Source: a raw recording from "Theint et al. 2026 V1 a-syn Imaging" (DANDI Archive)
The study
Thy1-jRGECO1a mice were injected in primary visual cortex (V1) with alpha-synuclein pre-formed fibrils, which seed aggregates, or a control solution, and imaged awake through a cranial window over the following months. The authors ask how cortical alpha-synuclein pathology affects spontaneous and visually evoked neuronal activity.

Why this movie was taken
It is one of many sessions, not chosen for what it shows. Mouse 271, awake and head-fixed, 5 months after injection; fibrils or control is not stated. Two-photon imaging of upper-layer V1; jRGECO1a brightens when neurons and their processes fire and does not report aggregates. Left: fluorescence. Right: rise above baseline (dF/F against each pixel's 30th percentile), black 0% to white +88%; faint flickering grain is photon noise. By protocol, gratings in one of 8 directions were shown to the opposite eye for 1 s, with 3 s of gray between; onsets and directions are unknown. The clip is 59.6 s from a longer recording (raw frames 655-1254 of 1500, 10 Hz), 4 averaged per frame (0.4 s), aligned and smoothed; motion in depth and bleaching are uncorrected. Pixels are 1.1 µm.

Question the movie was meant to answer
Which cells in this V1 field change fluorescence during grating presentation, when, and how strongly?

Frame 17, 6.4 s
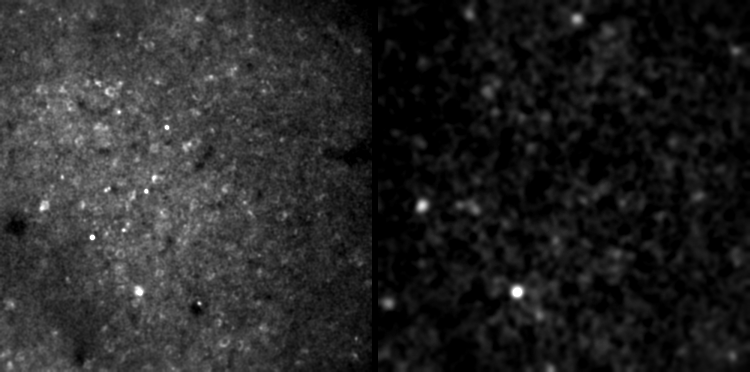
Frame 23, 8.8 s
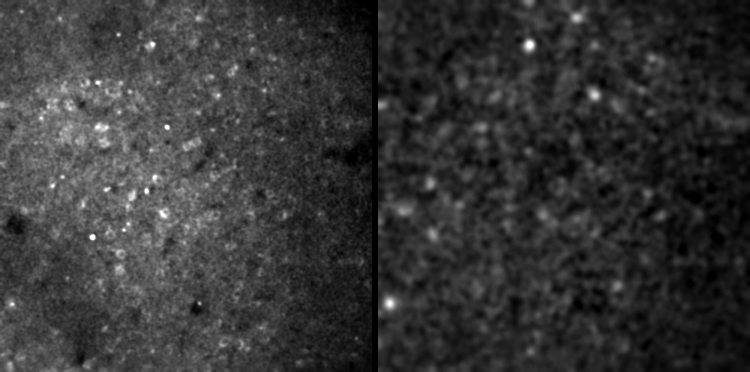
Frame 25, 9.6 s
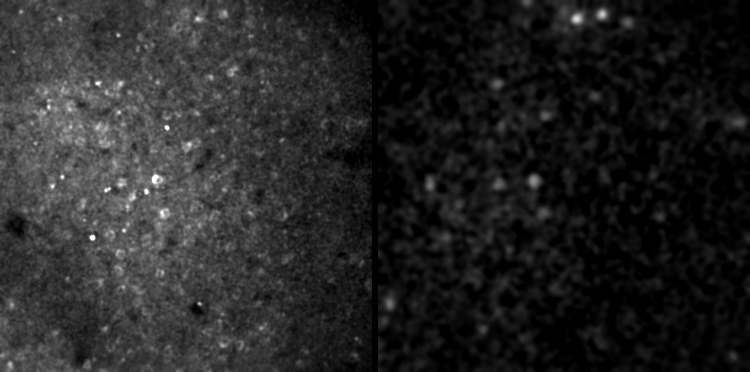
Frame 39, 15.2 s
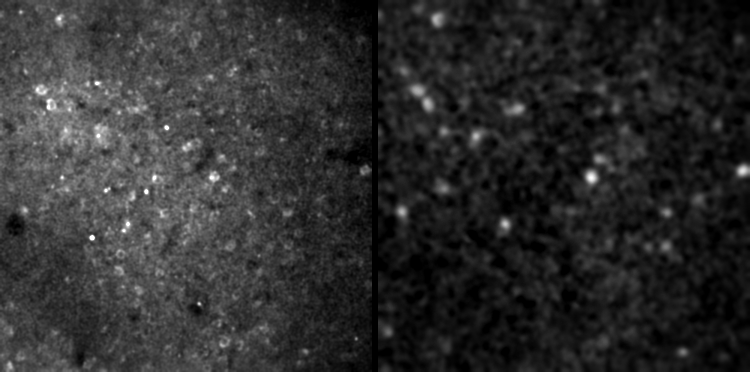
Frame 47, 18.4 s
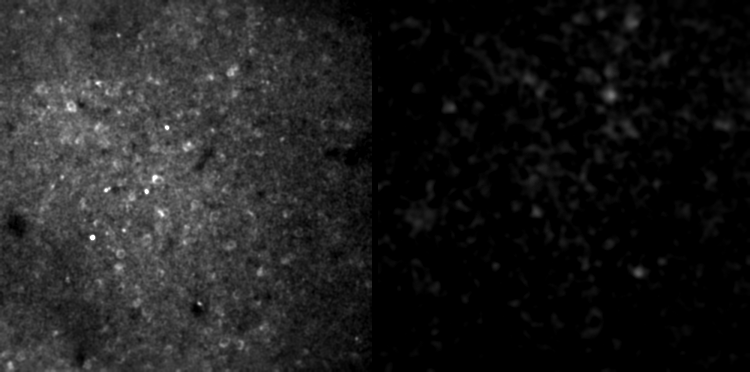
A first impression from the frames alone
Two separated cells fire together in two different neuropil lulls about 20 s apart. Seen: at 6.4-6.8 s these two somata fire strongly while the neuropil drops. At 27.2 s, in one of the deepest lulls, the left soma and a weaker spot at the lower soma's position are among the very few raised. The left soma also stands out at 30.0 s as the neuropil collapses. Known: in mouse V1 some neurons ('soloists') are weakly or negatively coupled to population activity. Inference: these cells may belong to a small group that fires when the population is quiet, perhaps released from shared inhibition or driven by the stimulus phase that silences others. The interval is about five 4 s cycles, so the same grating is also possible. Identity is judged by position, and sparse backgrounds make events easier to notice, so selection bias must be excluded.

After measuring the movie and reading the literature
Two V1 cells co-fire, not specifically in lulls
Two neurons about 0.14 mm apart in one mouse's visual cortex lit up together twice in a minute, 21 seconds apart, but only the second time in a true lull, and a general preference for quiet moments was not shown for the pair.

First, what could not be tested: grating times, behaviour and the full 1500 frames were unavailable, so neither the stimulus nor inhibition can be assigned as a cause. The lull tests that could be run came out against the claim for the pair. 

The co-firing is seen in 1 pair, 2 joint episodes, 1 clip. Cells A (left) and B (lower) lie about 0.14 mm apart and brighten at the same two places, to 1-2 px, at 6.4-6.8 s and 27.2-28.0 s. Their traces correlate at 0.65, above all 141 circular shifts. Without the first event r is 0.35, still above every shift, but 495 of 27,730 pairs do as well. Seven distant pairs here reach 0.65 against 0.3 expected. Strongly correlated pairs are therefore a feature of this clip. 

Lulls are real: stable puncta hold their brightness while neuropil falls. Only the second episode begins in a deep lull, where A and B are the only 2 of 236 cells above z 4. This is the best evidence for the reader. But the episode is as strong or stronger at 28.0 s, after neuropil recovers, and the first begins at neuropil rank 0.59 on the way down from a peak. 

B has no lull preference: mean event rank 0.50, with events at ranks 0.86 and 0.93. Joint frames have p=0.21. A does favour low neuropil (rank 0.27, p=0.014), but among 102 cells 5.5 this extreme are expected and 2 are found. Correlation between the pair is similar at low and high neuropil, 0.41 and 0.35. Of 86 strongly seeded distant pairs, 13 repeat and 1 repeats in the lowest fifth of neuropil. 

Selection explains the impression. Equally strong events stand 35.5 times above the frame mean in lulls, against 4.5 times in busy frames. Events are in fact rarest in lulls, in all six clips, and 3 of 1159 detected cells are negatively coupled. In the same field a month earlier, without gratings, the pair correlates at only 0.09, though B's match is weak. 

The nearest work opened, PMC8376248, already describes coactive V1 pairs and transient ensembles; PMC6557841 and PMC13171287 cover weakly coupled cells. Nothing established here is left as new. The source preprint could not be read.

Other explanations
1. Same grating shown twice. For: neuropil's largest spectral peak is 0.25 Hz; the interval is 20.8-21.2 s, 5.2-5.3 cycles. Against: event frames only weakly phase-locked (vector strength A 0.32, B 0.24; non-independent frames). Onsets and directions unavailable, so untestable. About 0.4 as the cause of co-firing; compatible with the best explanation. 
2. Lull-active ensemble released from shared inhibition. For: frame 69 exclusivity, A's event rank. Against: B's ranks, joint p=0.21, first event off a peak, no excess of such ROIs or pairs. Inhibition was not measured. About 0.05. 
3. A alone is a weakly coupled cell (soloist). A's coupling is not distinguishable from zero (p=0.20). About 0.4; compatible with the best explanation and a known kind. 
4. Depth motion, laser dips or over-subtraction. Against: stable puncta unchanged in lulls; spots rise without subtraction (coefficient 0: frame 69 z 4.3 and 2.3, so B's is modest uncorrected; frame 71 8.2 and 3.0), a check. Under 0.03. 
5. Different cells at 27.2 s. Against: positions agree within 1-2 px. Under 0.03.

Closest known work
Nearest: PMC8376248 (passages opened), awake mouse V1 layer 2/3, coactive pairs tested by circular shifts, stable and transient ensembles, under half of cells active in both sessions. Same: distant co-firing pair, possibly not repeating. Differs: no selection by lull. Nothing established here remains as new. 
PMC6557841 (passages opened): mouse V1 network-uncoupled 'soloist' SST cells. Same: active but uncoupled. Differs: identified interneurons; ours are untyped. 
PMC13171287 (passages opened): macaque V1/V4 soloists and choristers across ON/OFF states. Differs: spikes, macaque. 
PMC11015011 (passages opened): V1 onsembles and offsembles. Differs: inactivated during preferred stimuli, group-level. 
PMC11934222 (abstract opening only): minority of anticorrelated rat frontal cells in nonREM. Differs: area, species, state. 
PMC4449271 (tried from a remembered id, not available).

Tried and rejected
Needed tests that could not be run: all 1500 raw frames, grating onsets and directions, running or pupil. 
Data handling: averaging 4 frames (0.4 s) merges events up to 0.4 s apart, so strict simultaneity and firing order are unknown; it cannot create episodes lasting several frames at two fixed sites. The single plane leaves other depths unseen. The 60 s excerpt limits A to nine event frames and may create an apparent preference. The dF/F display makes lull events conspicuous. 
The sharpness index (r -0.74 with neuropil) is normalised by the same brightness, so not used as a focus measure; it does not by itself exclude focus change. Saturated puncta show spurious negative slopes; the stable set excludes them. Cross-session ROI matching gave 16 of 159, and pair correlations did not carry over (r -0.01), so the null at 4 months is weak. rec_16235799 did not register. Stimulus phase folding was inconclusive. The local neuropil slope was fitted per ROI; coefficients 0 to 1.0 leave A-B r at 0.65-0.66, but at coefficient 0 A's r with neuropil is +0.16 rather than negative.

